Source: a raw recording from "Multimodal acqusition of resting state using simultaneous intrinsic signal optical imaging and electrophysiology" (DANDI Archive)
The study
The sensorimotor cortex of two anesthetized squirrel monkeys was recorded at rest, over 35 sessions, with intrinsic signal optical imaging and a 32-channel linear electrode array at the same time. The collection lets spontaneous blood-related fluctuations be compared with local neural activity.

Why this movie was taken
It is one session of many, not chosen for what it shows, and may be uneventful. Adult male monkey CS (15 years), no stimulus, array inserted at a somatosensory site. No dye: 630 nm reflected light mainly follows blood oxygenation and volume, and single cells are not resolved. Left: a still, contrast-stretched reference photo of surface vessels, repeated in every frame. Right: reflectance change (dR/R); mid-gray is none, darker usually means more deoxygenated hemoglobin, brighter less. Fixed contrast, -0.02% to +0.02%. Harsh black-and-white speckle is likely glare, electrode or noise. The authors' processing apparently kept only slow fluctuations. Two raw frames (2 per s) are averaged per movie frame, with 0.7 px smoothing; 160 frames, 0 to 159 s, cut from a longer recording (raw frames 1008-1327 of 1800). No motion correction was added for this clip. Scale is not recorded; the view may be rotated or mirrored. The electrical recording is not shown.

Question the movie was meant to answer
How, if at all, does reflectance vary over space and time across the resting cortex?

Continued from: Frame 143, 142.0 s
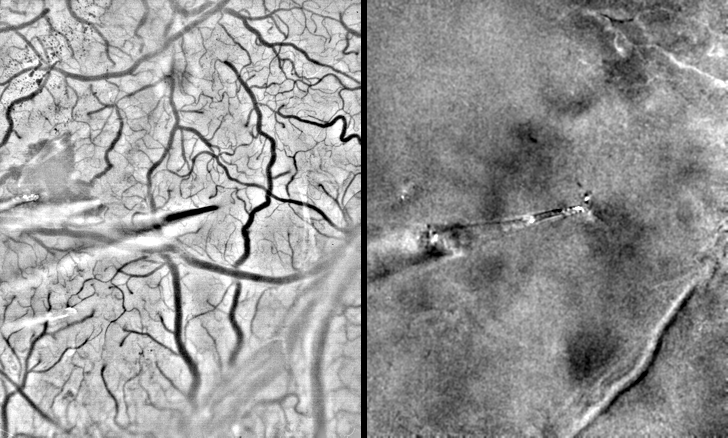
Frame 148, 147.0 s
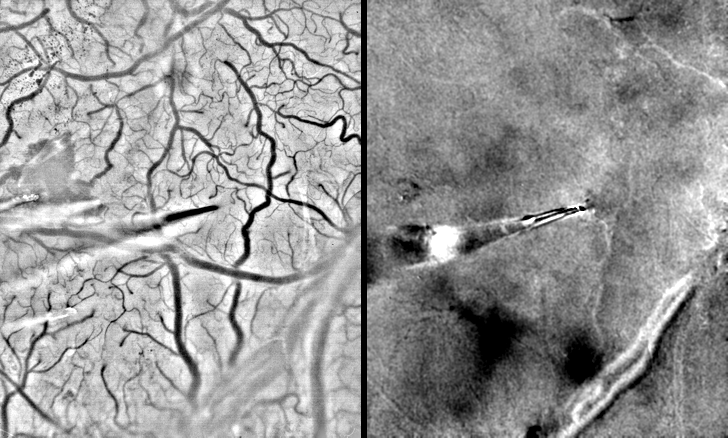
The cortex below the shaft swings into a strong dark phase a few seconds after its neighbour. The focus near the large vessel's lower end deepens to about 144 to 146 s, now centred clearly between the two sites that were dark near 127 s, and eases slightly at its margins by 147 s. Between the shaft and that focus, diffuse darkness gathers into branching streaks by 145 s and passes the display range by 146 to 147 s. Deoxyhemoglobin or blood volume is probably rising in two separate territories; the branching outline suggests filling microvessels contribute. Staggered vessel tone or neural drive fits better than a spreading wave. Shaft glare brightens simultaneously, but the new core lies well away from it.

Above the shaft, beyond the tip and near the upper vessels, dark patches fade, so territories keep their own timing.

The pale upper vessel dims gradually, as passing oxygenation would. The vein passing the tip gains a thin pale line from 144 s, but along one edge only, with little change at its centre, so slight movement explains it better than fresher outflow. The large vessel's edges split and strengthen meanwhile.

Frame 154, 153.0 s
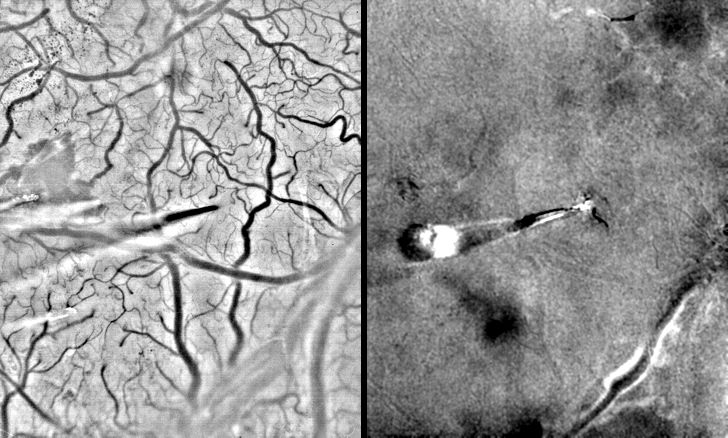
The cortex below the shaft passes its dark peak and begins to clear, a few seconds behind its neighbour. The focus near the large vessel's lower end fades in place from 148 s and is essentially gone by 151 to 152 s, while the one below the shaft stays saturated to 148 to 149 s, then shrinks to a compact core by 153 s. Deoxyhemoglobin or blood volume is probably being diluted in each territory on its own schedule. Fine dark vessels run from the shrinking focus toward a nearby vein at 148 to 151 s and fade by 153 s, as draining deoxygenated blood would.

Near the upper vessels, a dark patch deepens steadily to 153 s, and tissue beyond the large vessel darkens from 151 s, so the territories remain staggered.

The vein passing the tip loses its pale line as the large vessel's pale bands vanish and reverse into a dark interior between bright edges. This shared timing weakens my outflow reading and favors movement. A short segment beside the tip turns black, possibly from shifting fluid or glare.

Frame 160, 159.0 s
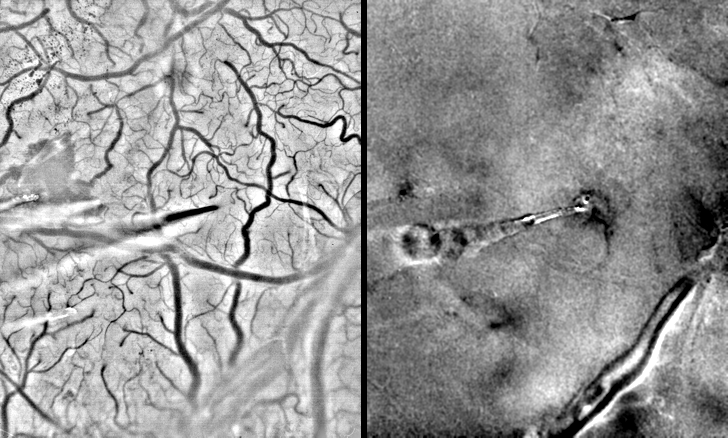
The cortex below the shaft almost completes its clearing as the dark signal rises elsewhere. The compact core shrinks steadily to a thin remnant by 159 s, and tissue near the large vessel's lower end, mildly light since about 153 s, becomes distinctly light from 156 s. Deoxyhemoglobin or blood volume is probably falling in both, with the earlier territory again ahead. Near the upper vessels, the dark patch fades while adjoining tissue brightens.

Beside the large vessel's upper end, a dark patch grows from 155 s close to the display limit by 159 s, where others peaked near 24 s and 85 s. This recurrence suggests a favored vascular territory or neural source, though fluid or shadow remains possible. Darkening also spreads around the tip and along a thin line near the passing vein, but its contact with the electrode makes it uncertain.

The large vessel's pale interior returns between dark edges, from local displacement or caliber change. Overall, relative to the field average, resting reflectance varies in local, recurring, irregular and staggered swings. Any swing shared by the whole field has been removed, and the neural contribution remains unresolved without the recording.

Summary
Resting cortex balances its neurons' oxygen use against blood delivery, which arteriolar muscle, astrocytes and neurons adjust. At 630 nm, a rise in deoxyhemoglobin or blood volume darkens tissue; fresher inflow lightens it. Over 159 s, separate territories of this cortex swung, mostly in place, relative to the field average. That average is held at zero throughout, so any swing shared by the whole field is invisible here. Below the shaft, one fixed site was light at 5 s, mildly dark at 12 s, light at 18 s, dark at about 40 s, light at 54 s, dark at 62 s and light at 80 s. Later dark phases came near 92 (weak), 107, 117 and 149 s, with light phases near 99, 125 (weak) and 135 s. Dark peaks came roughly 10 to 32 s apart. Tissue around the tip, near the upper vessels and beside the large vessel had its own timing, often opposite. Tissue was most even near 13, 30, 95, 103 and 113 s. Some fine vessels darkened and cleared with their tissue, as draining microvessels would. The large vessel's changing edges did not follow the slight shifts of the whole tissue; local displacement or caliber change remain possible.

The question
The movie answers partly. It clearly shows that reflectance varies locally, over seconds, in recurring but irregular swings. At 60 s the territories below the shaft and beyond the tip are dark together; at 89 s both are nearly level while the large vessel's upper end is still dark; at 128 s foci sit beside the large vessel and near the upper vessels; at 159 s the large vessel's upper end is dark again while the focus below the shaft is a remnant. Local changes are around or above 0.02%, since several saturate the display. The movie cannot show whether vessel tone also changed globally, nor the cause: vasomotion, neural drive and residual movement overlap, and glare hides tissue at the shaft. Nearly all the signal lies between 0.01 and 0.1 Hz, and random signals limited to that band give similar intervals, so the rhythm itself is not evidence for vasomotion. Straight-edged patches near the shaft, for example at 53 to 62 s and 98 to 100 s, are probably partly imaging artifacts.

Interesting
1. Swings return to the same sites: below the shaft (dark or light at nearly one point from 40 to 153 s), beside the large vessel's upper end (24, 85, 159 s), beside its lower end (0 and 127 s) and, less exactly, near the upper vessels (4, 60, 128 s). The lower-end focus at 144 s is a neighbour, lying between the two foci of 127 s. Each could be one arteriole's territory or a recurring neural source. Recurrence is fairly certain, its cause is not. Map foci across sessions against arterioles and array activity.

2. Neighbouring territories often oppose each other, as at 79 to 81 s. They could have independent tone or compete for shared flow. Confidence is low to moderate, because removing the field average, as seen here, can create or exaggerate opposition, as argued for resting-state fMRI [PMC4923135]. Reanalyze raw frames, and measure arteriole diameter and flow directly.

3. Veins do not all behave alike. The upper far-edge vein swings strongly in its own right, light near 22 and 143 s and dark near 54 s, beyond its flanking tissue, so its oxygenation or caliber probably changes. The vein passing the tip looks pale at 21 and 78 s mainly because tissue beside it darkens. Fine vessels below the shaft lag their tissue by about 2 s near 64 s, but show no consistent lag overall. Confidence is low to moderate, given movement. Register frames, compare each vein with its own baseline, and add an isosbestic wavelength such as 570 nm to separate volume from oxygenation.

